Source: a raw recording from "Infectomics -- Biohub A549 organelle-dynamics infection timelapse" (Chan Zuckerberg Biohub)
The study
Live A549 human lung adenocarcinoma cells carrying fluorescent reporters were imaged in 3D over time on Mantis, a combined label-free and light-sheet fluorescence microscope, under three conditions: uninfected, dengue virus (MOI 5) and Zika virus (MOI 5). With this marker, 81 fields were filmed per condition, one well each.

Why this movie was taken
It is one field of the Zika well (B4), part of a systematic collection on organelle dynamics during infection; it was not chosen for what it shows and may be uneventful. Left panel: fluorescence, green = CAAX-mScarlet (plasma membrane), magenta = H2B-IFP (nucleus). Right panel: label-free phase of the same field, one plane. No channel reports which cells are infected. 0.260 µm per pixel; 11 frames, 120 min apart, from 5 h to 25 h after infection (taking the archive's 'hours post perturbation' as the first frame). Fluorescence is a projection that may not span the cells' whole depth, shown at gamma 0.7 with fixed contrast; the brightest parts can saturate. Bleaching, drift and focus are not corrected. Fields of one well can overlap, so they are not independent replicates.

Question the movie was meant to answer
What, if anything, changes in the shape, membrane, nuclei, number and position of cells in a Zika-exposed well between 5 h and 25 h, compared with uninfected and dengue wells?

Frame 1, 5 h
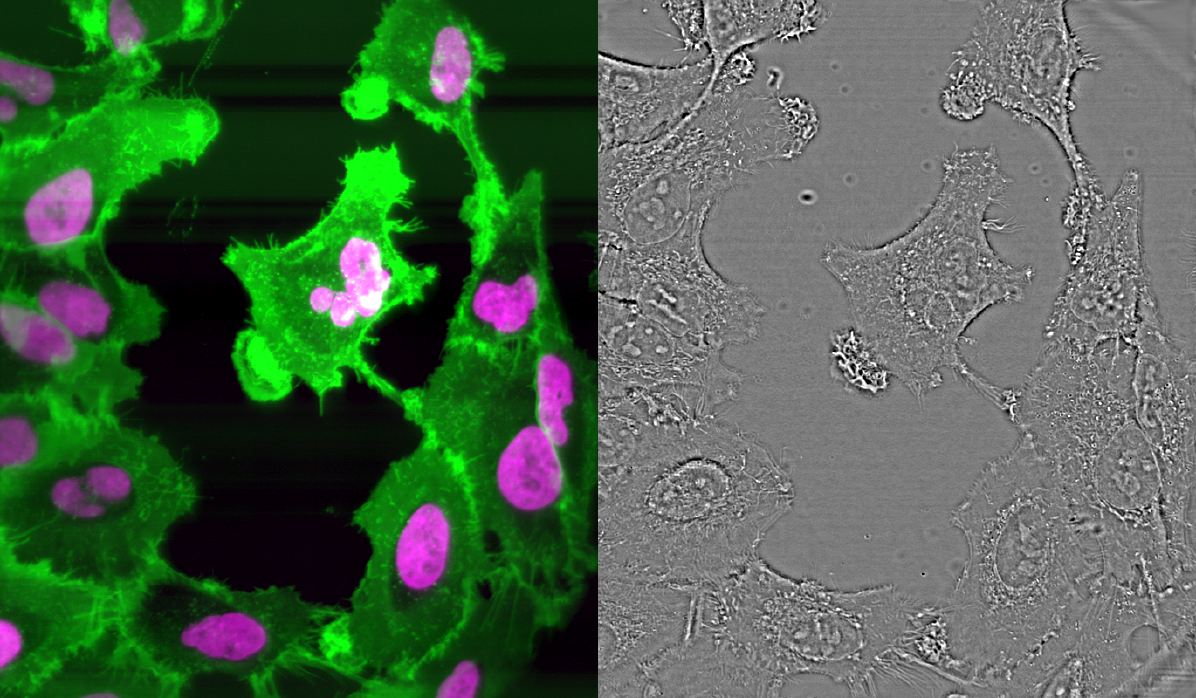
These A549 lung carcinoma cells are crawling, spreading epithelial cells around open substrate, and the experiment asks whether Zika exposure alters them. CAAX-mScarlet is held in the inner plasma membrane by its lipid tail, so folded or stacked membrane shines brightest; H2B-IFP marks chromatin. In other work, flaviviruses enter by endocytosis and replicate on remodelled ER, with progeny usually appearing after roughly half a day, so 5 h is early, and neither label shows which cells carry virus.

The cells look adherent and active. Several push out ruffles, seen as dense CAAX folds at cell margins that match crumpled membrane in phase, and fine filopodia or retraction fibres fringe their edges. Neighbours form a loose sheet around the gap, while one cell within it keeps a thin membrane bridge to the cells beside it. That cell's chromatin is split into a large lobed mass and several smaller rounded bodies, yet it remains spread and ruffled, which argues against late apoptosis. Faulty chromosome segregation in an earlier division is a likely cause, common in cancer lines and hard to blame on a 5 h infection. A few other nuclei look lobed in H2B, but the seemingly paired one in the lower left sheet is a single smooth oval in phase, so the fluorescence projection probably misses part of its depth. Most nuclei are smooth ovals, with nucleoli visible in phase. No cell is clearly in mitosis.

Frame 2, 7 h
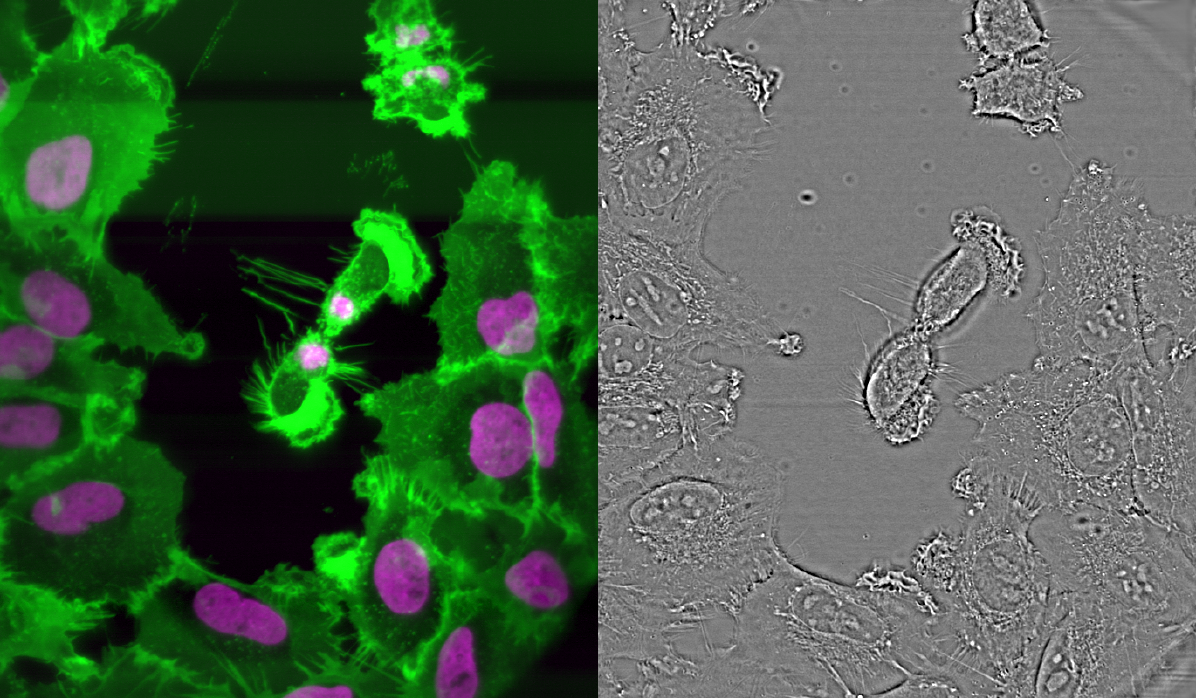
The cell with fragmented chromatin has apparently divided, as has the cell at the top of the gap. In place of the central spread cell are two compact cells joined at a narrow waist, each with one small, dense H2B mass near the junction, as expected in late cytokinesis before chromatin fully decondenses. Mitosis itself fell between frames. The lobed nucleus therefore did not prevent division; its separate bodies may have been regathered when the nuclear envelope broke down, but lost or unevenly shared chromosomes cannot be excluded, especially if the projection misses some depth.

The central daughters are already respreading, with CAAX-rich ruffles at their outer ends, probably where Rac-driven actin assembly pulls them apart. Retraction fibres and membrane remnants mark the mother's former footprint, and its bridge to the neighbouring cell is gone. The upper pair is also compact, with small, irregular chromatin masses. Around them, interphase cells keep spreading along the gap. Cycling evidently continues in this well, though these cells' infection status is unknown.

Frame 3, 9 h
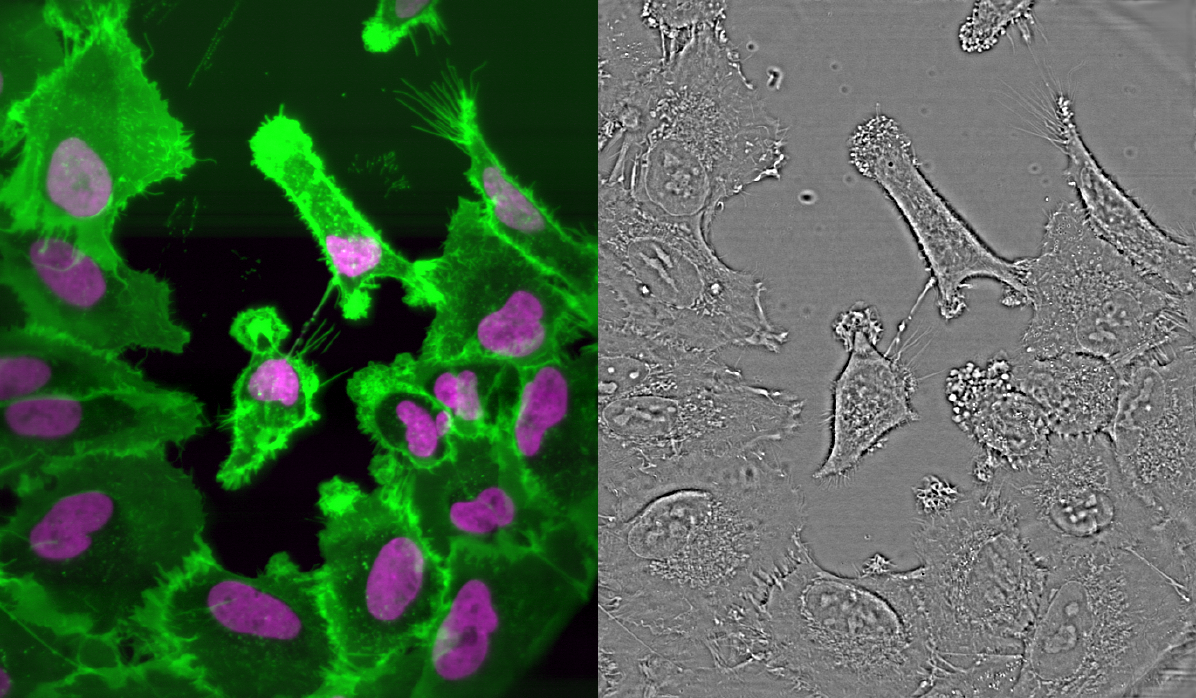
The two central daughters have entered G1 and are pulling apart. Each small, dense H2B mass has swollen into a larger nucleus, as expected when chromatin decondenses and nuclear import resumes. Both cells have also repolarised: the upper one is elongated, with a CAAX-rich front at one end and a process touching the neighbouring sheet, and the lower one now ruffles on its sister's side.

A thin, beaded tether still joins them, and it carries chromatin: a continuous H2B thread, about 20 µm long, runs along it from one nucleus to the other, while the retraction fibres beside it show no such line. This is best read as a chromatin bridge, a sign that chromosomes were fused, entangled or incompletely separated in the division of the abnormal mother. Bridges are known to trigger the Aurora B checkpoint and delay abscission [PMC10131833], so the cells are probably still joined.

At the gap's right edge, two smaller, lobed nuclei with a small body between them replace one large round nucleus, probably another division. The upper pair has dispersed, with one cell partly out of view. Crawling and cycling continue, and no change here can be assigned to Zika.

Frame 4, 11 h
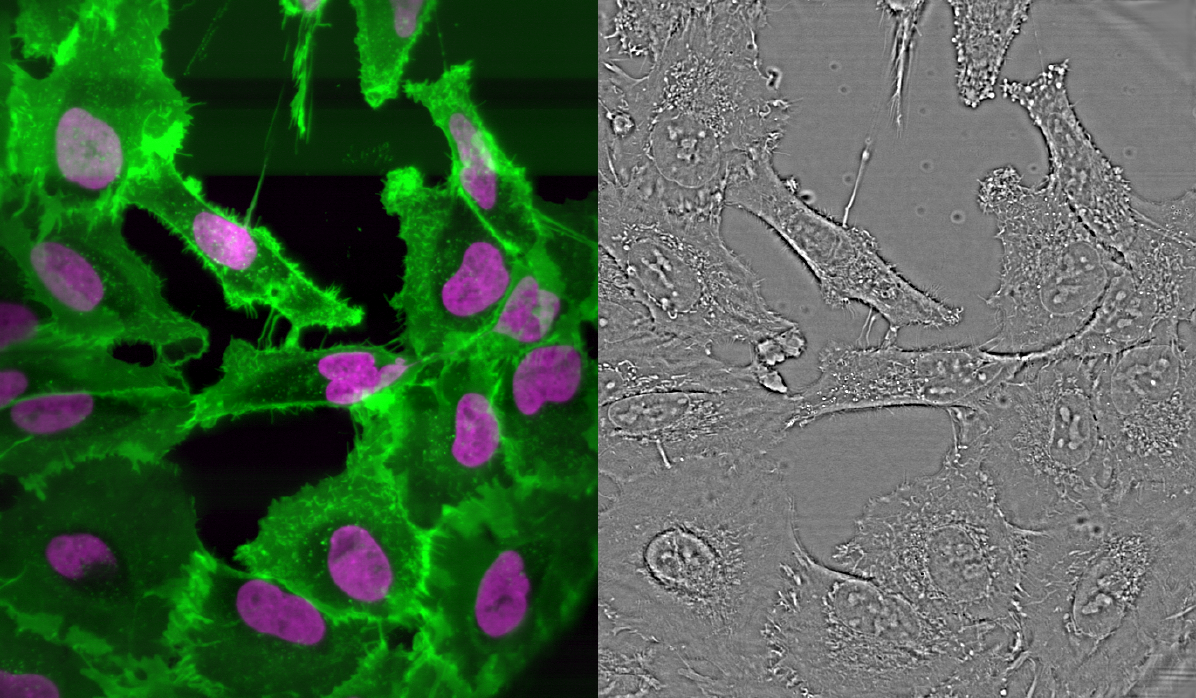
The post-mitotic cells are now migrating as spread, polarised interphase cells, and both sister pairs are moving apart with chromatin still stretched out behind them. Following the central pair is partly inference across a two-hour gap. The lower daughter has probably crawled up to the left sheet, its nucleus now a larger, smooth oval, while its sister has gone toward the top edge, where trailing retraction fibres and a sliver of nucleus remain. A thin beaded strand runs from the remaining cell in that direction, so the tether has probably stretched rather than been cut. H2B signal leaves the nucleus along this strand and fades over roughly 15 µm, which supports a stretched chromatin bridge, though its far end cannot be followed.

The pair at the gap's right edge shows a second bridge. One daughter has stretched leftward across the gap, and its lobed nucleus tapers into an H2B thread that runs along the membrane link nearly all the way to its sister's nucleus. Chromatin that failed to separate, pulled out by migration, explains this best. Two bridging divisions in one small field fit a chromosomally unstable cancer line; nothing here ties them to virus. Neighbours remain flat and adherent, with no evident virus-induced damage.

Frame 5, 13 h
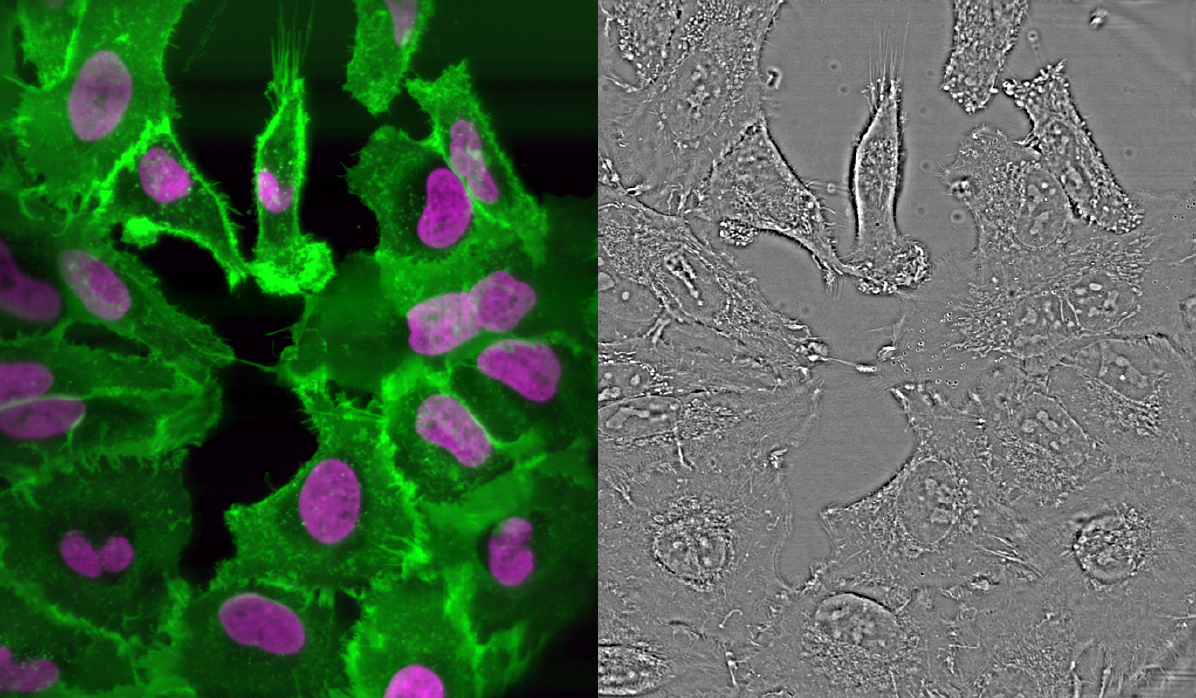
The cells facing the gap are switching direction, so their migration is exploratory rather than a steady advance. An elongated cell, probably the central daughter that left toward the top edge, has reversed. It now leads into the gap with a broad, CAAX-dense ruffle, likely Rac-driven, and trails retraction fibres behind. Its front meets the tip of its presumed sister, and the long strand is no longer visible. Its H2B stops at an abrupt edge and is much weaker in total than expected, so its nucleus lies partly beyond the projected depth and a bridge there could be missed.

The cell that spanned the gap has pulled back to the right, leaving a thin fibre to the left sheet and a wide, flat lamella. Its nucleus abuts its sister's and looks smoother, with no separate tapering body. The two nuclei have come together again, so any chromatin thread between them would be slack or hidden.

In two lower cells, H2B looks notched or bilobed, but phase shows each nucleus as a single rounded outline with nucleoli inside it. These notches therefore come from incomplete depth coverage rather than from real indentation, and they are not evidence for Zika's perinuclear ER factories. The granules around these nuclei in phase are ordinary for a spread cell.

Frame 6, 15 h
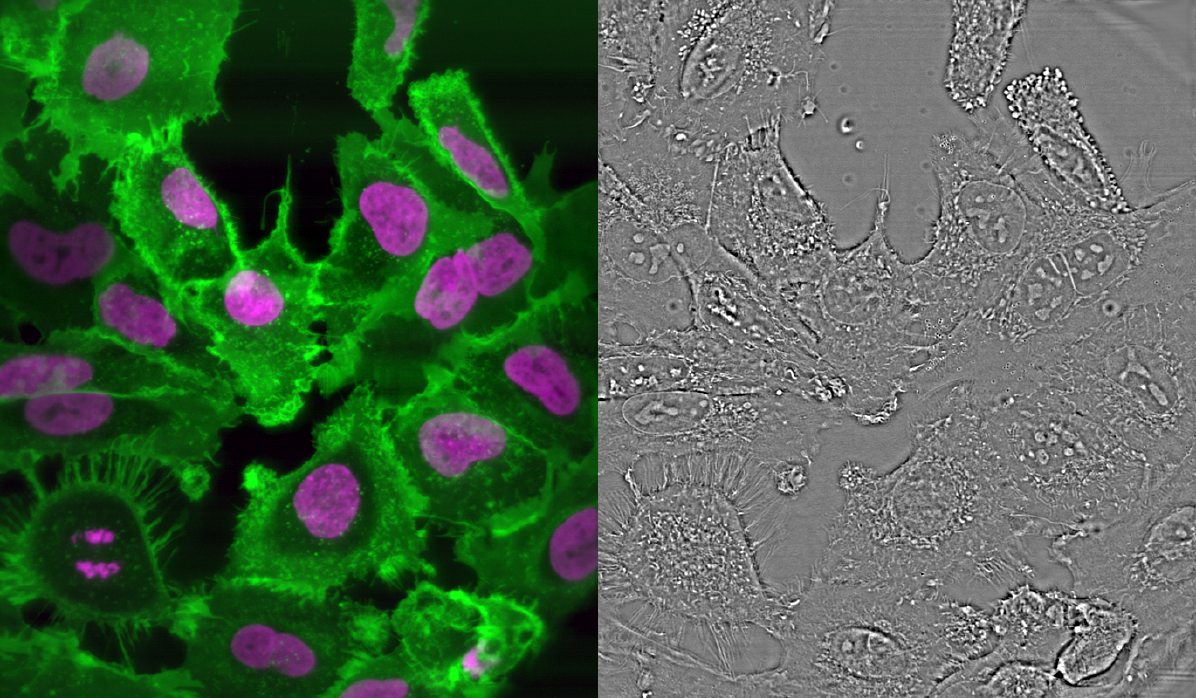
The lower-left cell is now in anaphase: H2B has resolved into two parallel chromosome plates about 9 µm apart, with no obvious lagging chromatin between them. Its margin has drawn in, leaving radial CAAX-rich retraction fibres that probably still anchor it, and phase shows a granular cytoplasm without a nuclear outline. So this cell's cycle was progressing normally at 15 h, although infected cells can still divide.

The central migrant has moved its body into the gap and spread against neighbours on both sides, splitting the opening. Its rear has shrunk to a thin tail. Its nucleus is now a full oval, partly because the flattened cell brings all of it within the imaged depth. Its presumed sister's nucleus carries a short, faint H2B point facing it, as expected if a chromatin bridge still starts there.

At lower right, a cell has become compact and heavily folded, with small, bright chromatin. It could be dividing or dying; one frame cannot decide, nor implicate Zika.

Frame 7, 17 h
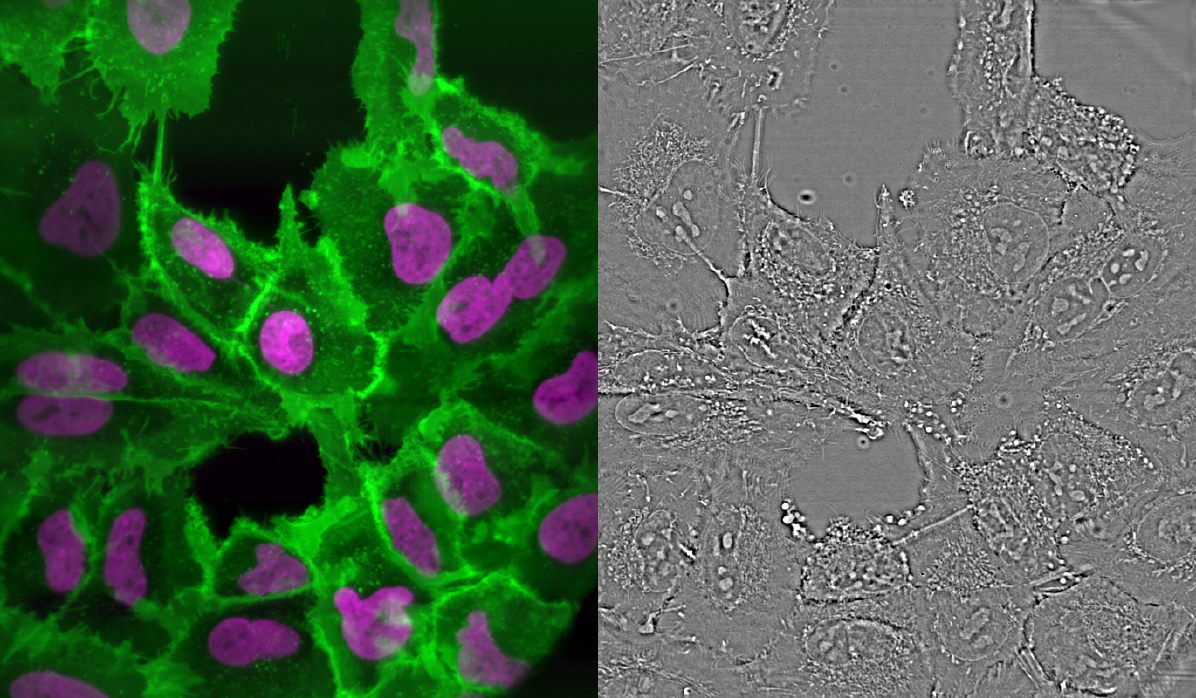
Division is filling the lower sheet, so cycling continues at 17 h. The anaphase cell at lower left has probably yielded two flat neighbours with decondensed nuclei and visible nucleoli, so any mitotic exit problem was not severe. The large cell below the opening has apparently divided too: two cells with smaller nuclei flank its former position, linked in phase by a thin straight strand, probably an intercellular bridge. The compact, folded cell at lower right has left no dead remnant, so it more likely divided or respread than died. Two spread cells with irregular nuclei occupy its area, but one holds about twice the H2B of the other, so they are either unequal sisters or not sisters at all.

The central migrant has lost its leading ruffle and settled against neighbours, with CAAX-rich contacts where membranes overlap or fold. This fits contact inhibition of locomotion. A fine H2B thread crosses this contact and can be followed over almost the whole 17 µm or so between the presumed sisters' nuclei, so the chromatin bridge has outlasted the cells' separation and reunion.

No loss of adhesion or obvious death points to Zika damage.

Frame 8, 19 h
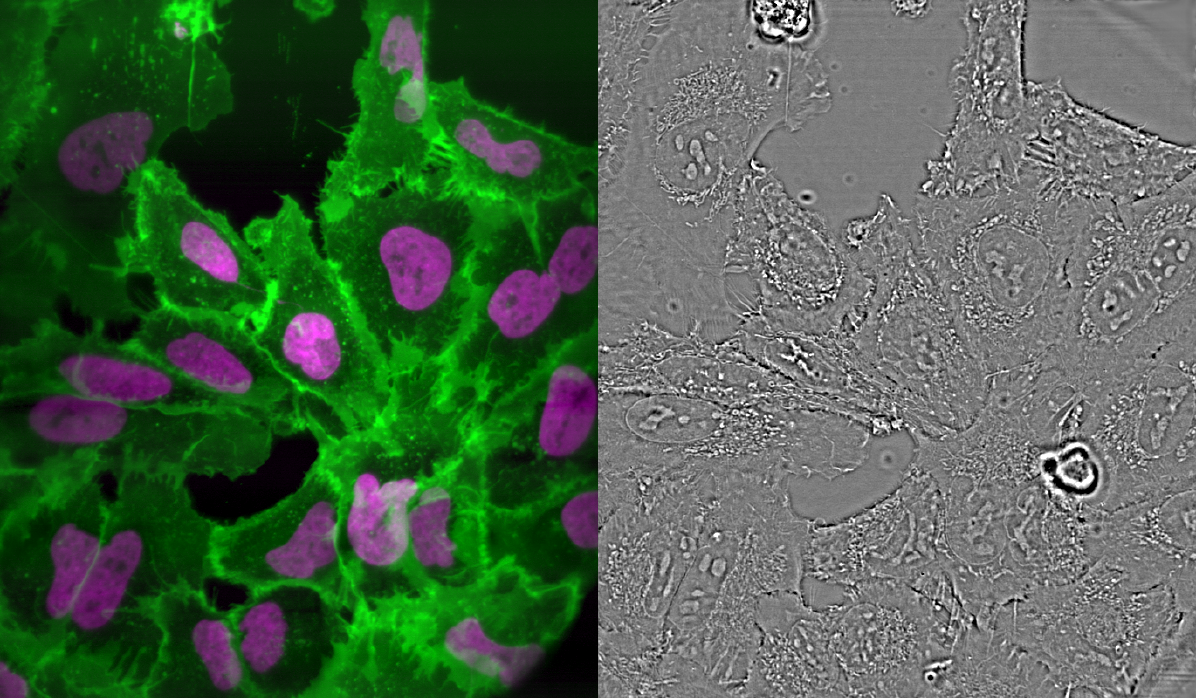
Cell loss is now joining cell division. The large cell at the top left has drawn up into a refractile, CAAX-dense clump with only a fleck of H2B in view, leaving fibres and membrane traces on the substrate while its neighbour spreads alongside. Below and right of centre, a second refractile body, about 13 µm across, sits in phase where a large oval nucleus lay at 17 h. That nucleus is gone from the H2B view and no neighbour accounts for it, so the cell has probably shrunk, died and lifted above the projected depth. Mitotic rounding would look similar for a single frame and remains possible. Zika can kill cells, but two bodies cannot show that it did so here.

The chromatin bridge between the central sisters remains visible: a fine H2B thread crosses their CAAX-rich contact almost to the second nucleus, about 12 h after division. Both stay spread, so the bridge is evidently tolerated. A lower cell has probably divided into two close nuclei. A thin lamella from the left sheet is narrowing the lower opening, which has shrunk by about a third since 17 h.

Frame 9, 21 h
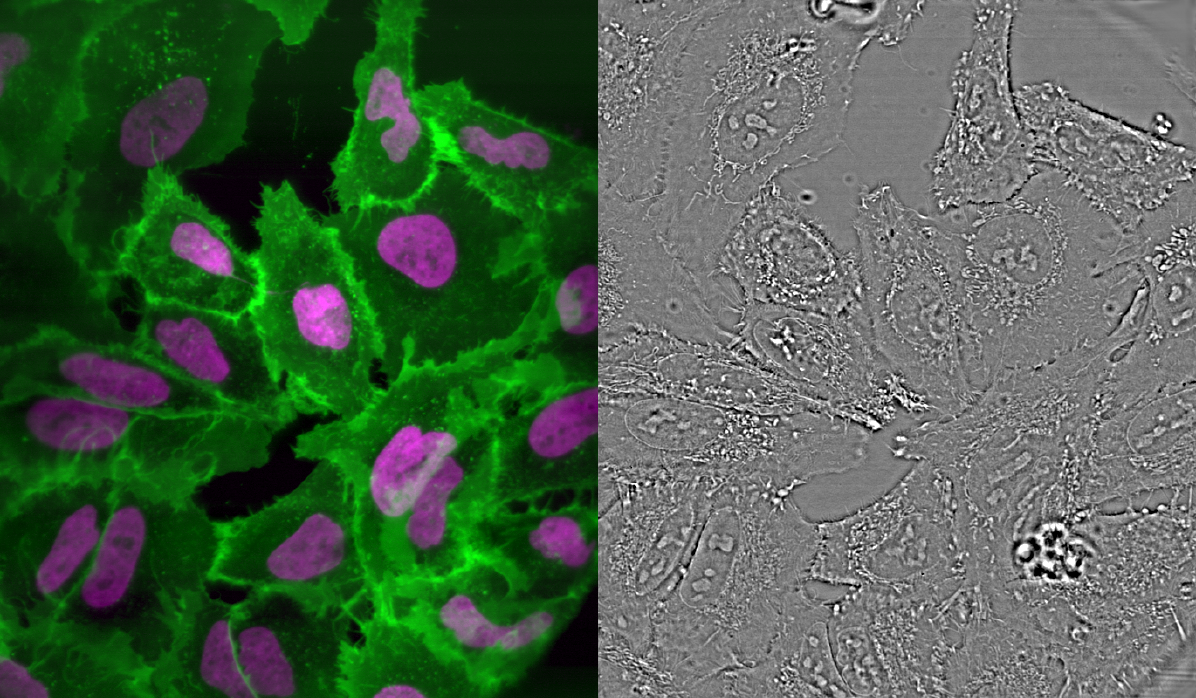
The chromatin bridge between the central sisters is persisting under tension rather than resolving: the H2B thread reaches both nuclei through a tightened CAAX-rich contact, about 14 h after division. Both cells remain spread, and the right one has extended a blunt, filopodia-fringed tip into the gap. In other cells, bridges like this stay intact for 3–20 h before they break or are resolved [PMC10131833].

Cell death is now the better reading of the refractile body in the lower sheet. A cluster of refractile beads lies about 20 µm away, as if it had broken up like an apoptotic cell, though it could be different debris. It lacks matching H2B and lies over intact cells. The top-left clump has mostly left view, and its neighbour has spread a broad lamella into the vacated space.

The lower opening keeps shrinking, but more slowly, and it has been drawn into a slit between the left sheet and the central cells, while the cell with the deeply lobed nucleus pushes a tongue into it. Most cells remain adherent, so Zika-driven damage is still unproven.

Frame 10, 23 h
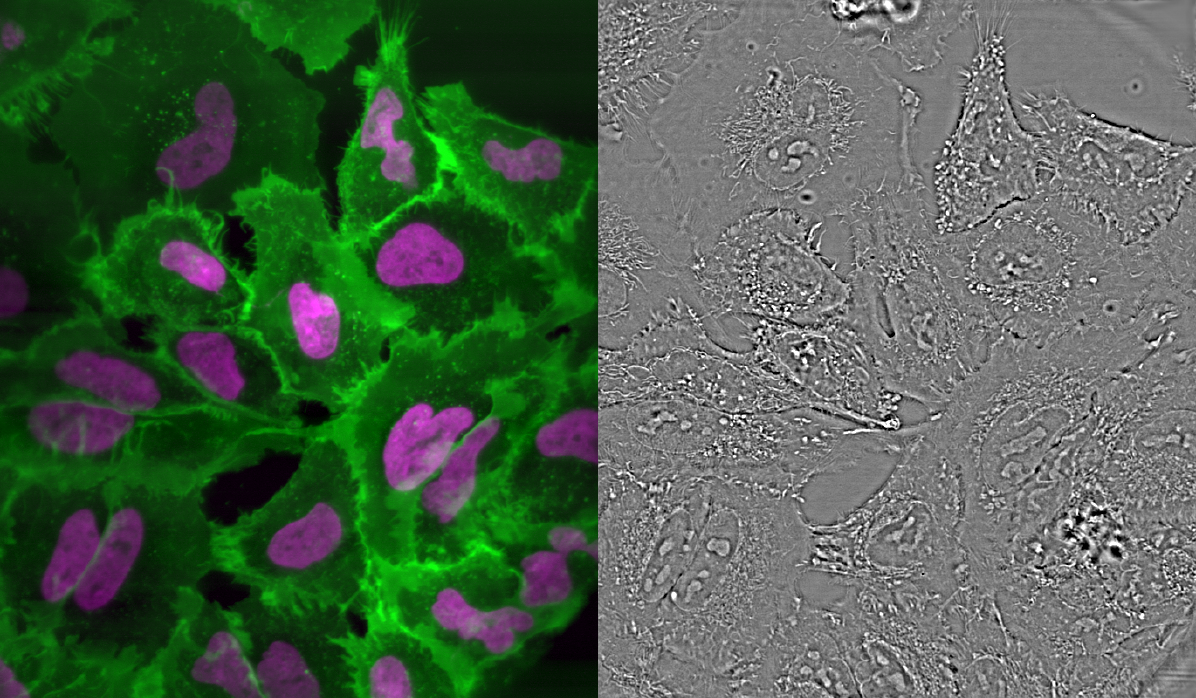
The chromatin bridge between the central sisters is losing tension and may be failing. The left nucleus has lost most of the drawn-out tip it had at 21 h and looks rounder, while the H2B thread is fainter and bends slackly from the contact toward a now notched right nucleus. Breakage near the left sister would explain this, but thinning or movement out of the projected depth could hide an intact strand. The right sister has meanwhile spread a broad, ruffled lamella into the upper gap.

Below, the tongue from the cell with the lobed nucleus now meets the left sheet, cutting the opening into separate holes.

The upper-left nucleus has bent around a patch of CAAX puncta, probably perinuclear endosomes or Golgi. Zika-remodelled ER could also indent it, but so could cell spreading. The refractile cluster has flattened into dark granules, consistent with collapsing cell debris, while surrounding cells remain adherent.

